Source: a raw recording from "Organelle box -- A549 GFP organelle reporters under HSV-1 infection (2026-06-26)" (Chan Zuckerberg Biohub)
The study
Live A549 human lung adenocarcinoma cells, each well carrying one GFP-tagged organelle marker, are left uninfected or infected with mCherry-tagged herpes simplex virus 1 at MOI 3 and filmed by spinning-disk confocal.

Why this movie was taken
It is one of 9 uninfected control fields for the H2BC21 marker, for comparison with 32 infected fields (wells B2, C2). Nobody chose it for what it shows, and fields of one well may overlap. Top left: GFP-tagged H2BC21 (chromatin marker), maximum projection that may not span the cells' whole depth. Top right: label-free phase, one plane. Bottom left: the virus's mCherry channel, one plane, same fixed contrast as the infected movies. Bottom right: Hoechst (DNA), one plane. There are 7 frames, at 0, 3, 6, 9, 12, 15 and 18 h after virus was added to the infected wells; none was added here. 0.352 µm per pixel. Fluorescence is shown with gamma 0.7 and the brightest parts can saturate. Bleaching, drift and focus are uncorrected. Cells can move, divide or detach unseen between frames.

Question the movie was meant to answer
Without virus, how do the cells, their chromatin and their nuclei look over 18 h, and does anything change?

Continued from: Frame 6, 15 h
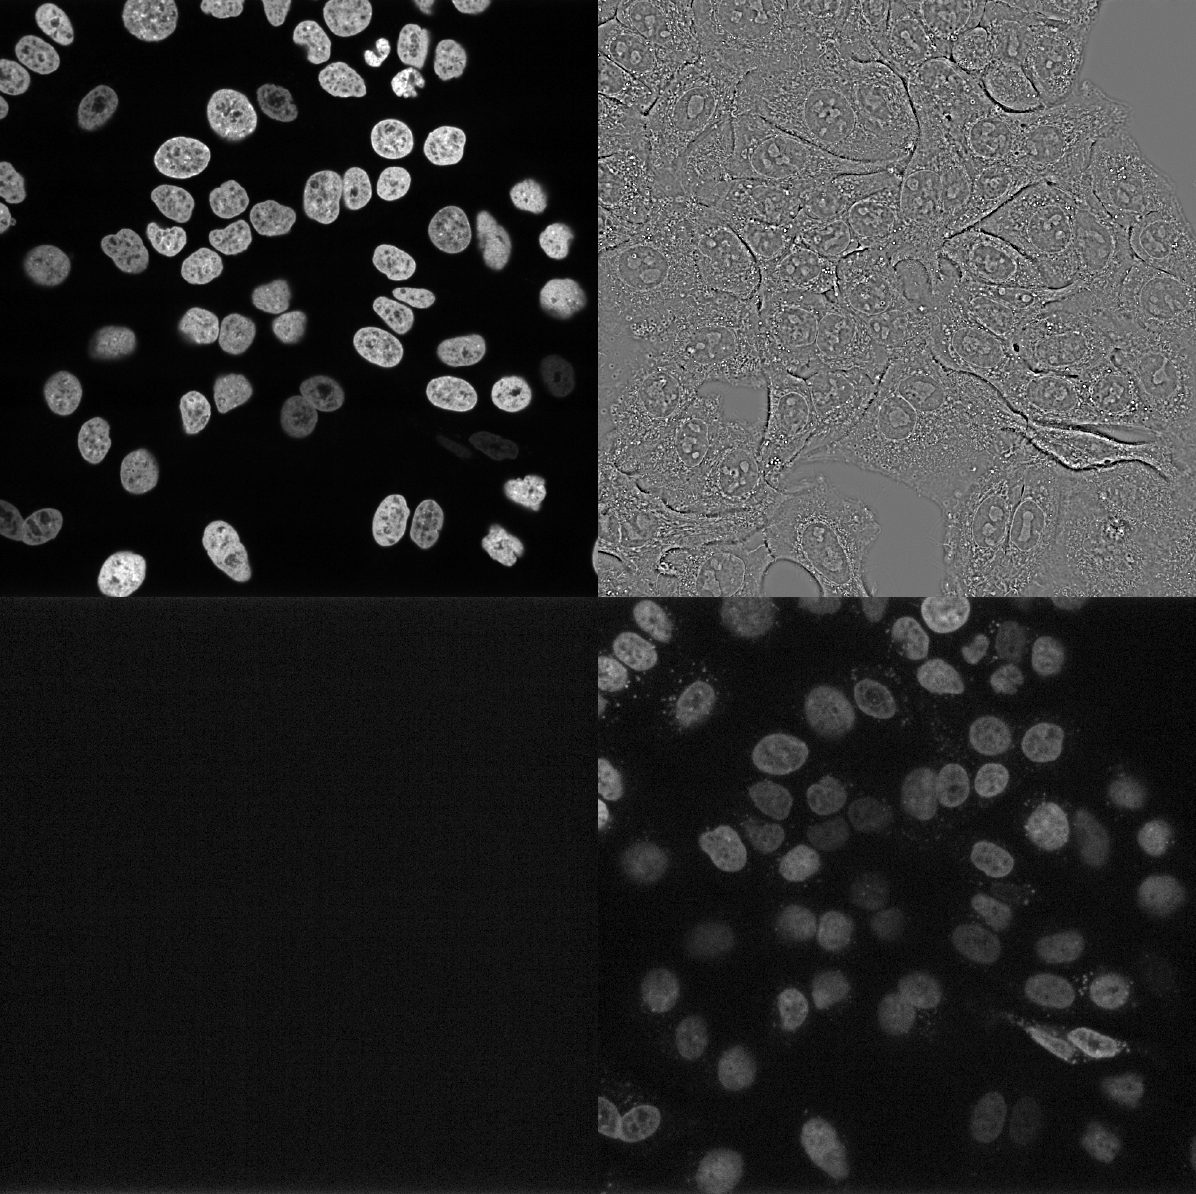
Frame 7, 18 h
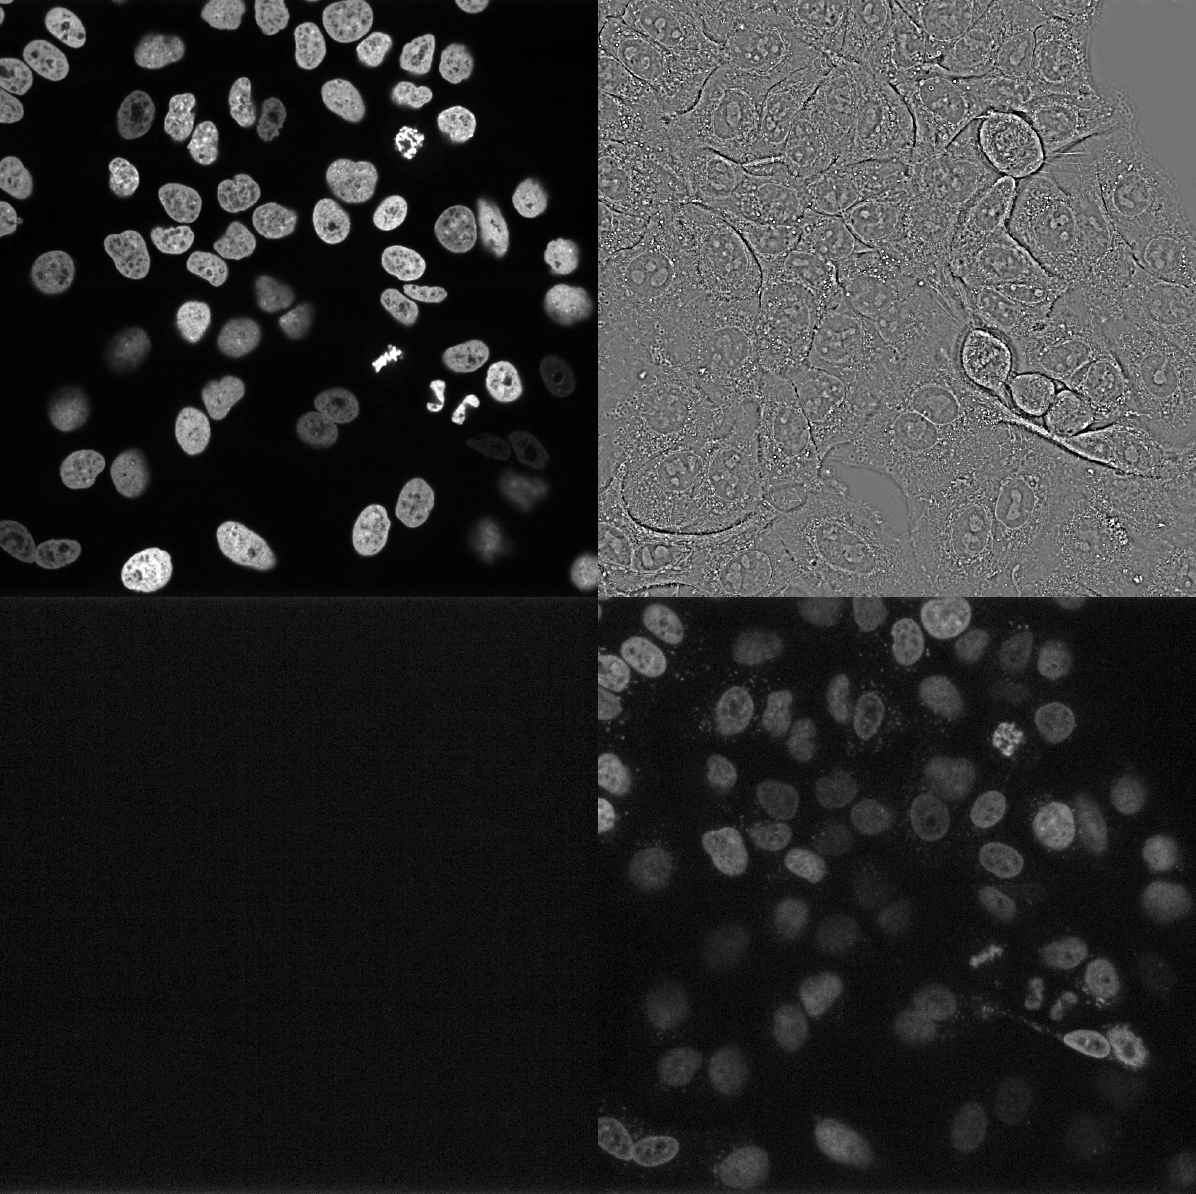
Mitotic figures are in view again, so the frame without any at 15 h was a matter of timing rather than arrest. Three nuclei that were smooth ovals at 15 h are now condensed in both H2B and Hoechst. Near the top, a rounded cell holds a ring of clumped chromosomes, in prometaphase or a metaphase plate seen end-on. In the right-hand part of the sheet, another rounded cell has a ragged plate edge-on. Beside it, an oval nucleus has become two compact, curved chromatin masses in small adjoining cells, so it probably entered and nearly completed mitosis within 3 h.

In the upper left, two large nuclei have given way to about four smaller, decondensed ones, probably from two unseen divisions. Of the two bright notched nuclei at the top, one has roughly doubled in area and filled out, as an early G1 daughter nucleus does, while the other has loosened but stayed small and constricted. The ragged pair near the lower edge is now too blurred to judge.

Cells have spread over much of the remaining gap, and the probable binucleate cell keeps both nuclei. With mCherry still blank, virus-free cells proliferate through 18 h; their strong chromatin changes are mitotic and reversible, while interphase nuclei in focus keep their texture and nucleolar holes.

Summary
A549 cells spread into a sheet by crawling and repeated division. Each division condenses chromatin, separates it and rebuilds nuclei with nucleoli, so H2B and Hoechst report cell-cycle state. At 0 h, loose islands held one apparent prophase nucleus and one rounded mitotic cell; by 3 h the latter had become two spread cells. A second cell rounded at 3 h and had divided by 6 h. At 9 h, several cells in one island were in prometaphase, metaphase or telophase, and by 12 h daughter nuclei had replaced them while others entered prophase or finished dividing. No condensed figures were in view at 15 h, but fresh daughter nuclei show that division had continued, and three cells were dividing at 18 h. Whole or partial nuclei in view rose from roughly 40 to roughly 70, through division plus some movement across the edges. Respreading daughters and crawling neighbours closed most of the open substrate, raising cell cover from about 70% to about 95% of the field. Some daughter nuclei stayed lobed for hours before becoming smoother. I saw no clear cell death, and mCherry stayed blank.

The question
The movie answers this clearly for this field. Without virus, the cells remain attached and proliferating, and the culture becomes crowded (0 versus 18 h). Interphase nuclei remain mostly oval, with fine chromatin and nucleolar holes, best seen in focus at 6, 9 and 15 h. Strong compaction occurs in mitosis and reverses, as the 9, 12 and 15 h frames show. Infected fields should therefore be compared after mitotic and newly divided nuclei, lobed or briefly ring-like (12 h), are set aside. The answer is only partial for subtle chromatin texture and Hoechst intensity, because focus, bleaching and dye loss are uncorrected (median nuclear Hoechst roughly halves over 18 h), and for mitotic duration, because 3 h gaps hide whole divisions. One field cannot give variation between wells.

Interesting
1. Two cells look binucleate: the migrating weak-H2B pair, and a central flat cell whose closely paired nuclei stay together from 0 to 18 h. Neither visibly divides while neighbours do, and the central pair's H2B-GFP roughly halves while several tracked undivided neighbours keep theirs. They may be tetraploid cells paused after failed cytokinesis, although such arrest is disputed (PMC554097); the fading could be reduced reporter expression or focus. I am fairly confident of shared cytoplasm, but not of arrest. A membrane label, longer filming and p21 staining would test this.

2. Hoechst-positive specks surround some nuclei, most strongly in the migrating pair (6–15 h). They could be dye in lysosomes, mitochondrial DNA or mycoplasma; I am sure of the specks, not their identity. Lysosome and mitochondrial markers, a mycoplasma PCR and an unstained control would separate these.

3. Mitoses cluster in space: in the main island at 9 h and in the right-hand cells at 18 h. Clustering in time is weaker, because several unseen divisions fell just before the 15 h frame. In neuroblastoma cells, cycle lengths correlate among relatives out to second cousins (PMC7018508), so shared lineage could explain this, or chance; my confidence is low. Filming every 10 minutes with lineage tracking and comparing with shuffled division times would test it.

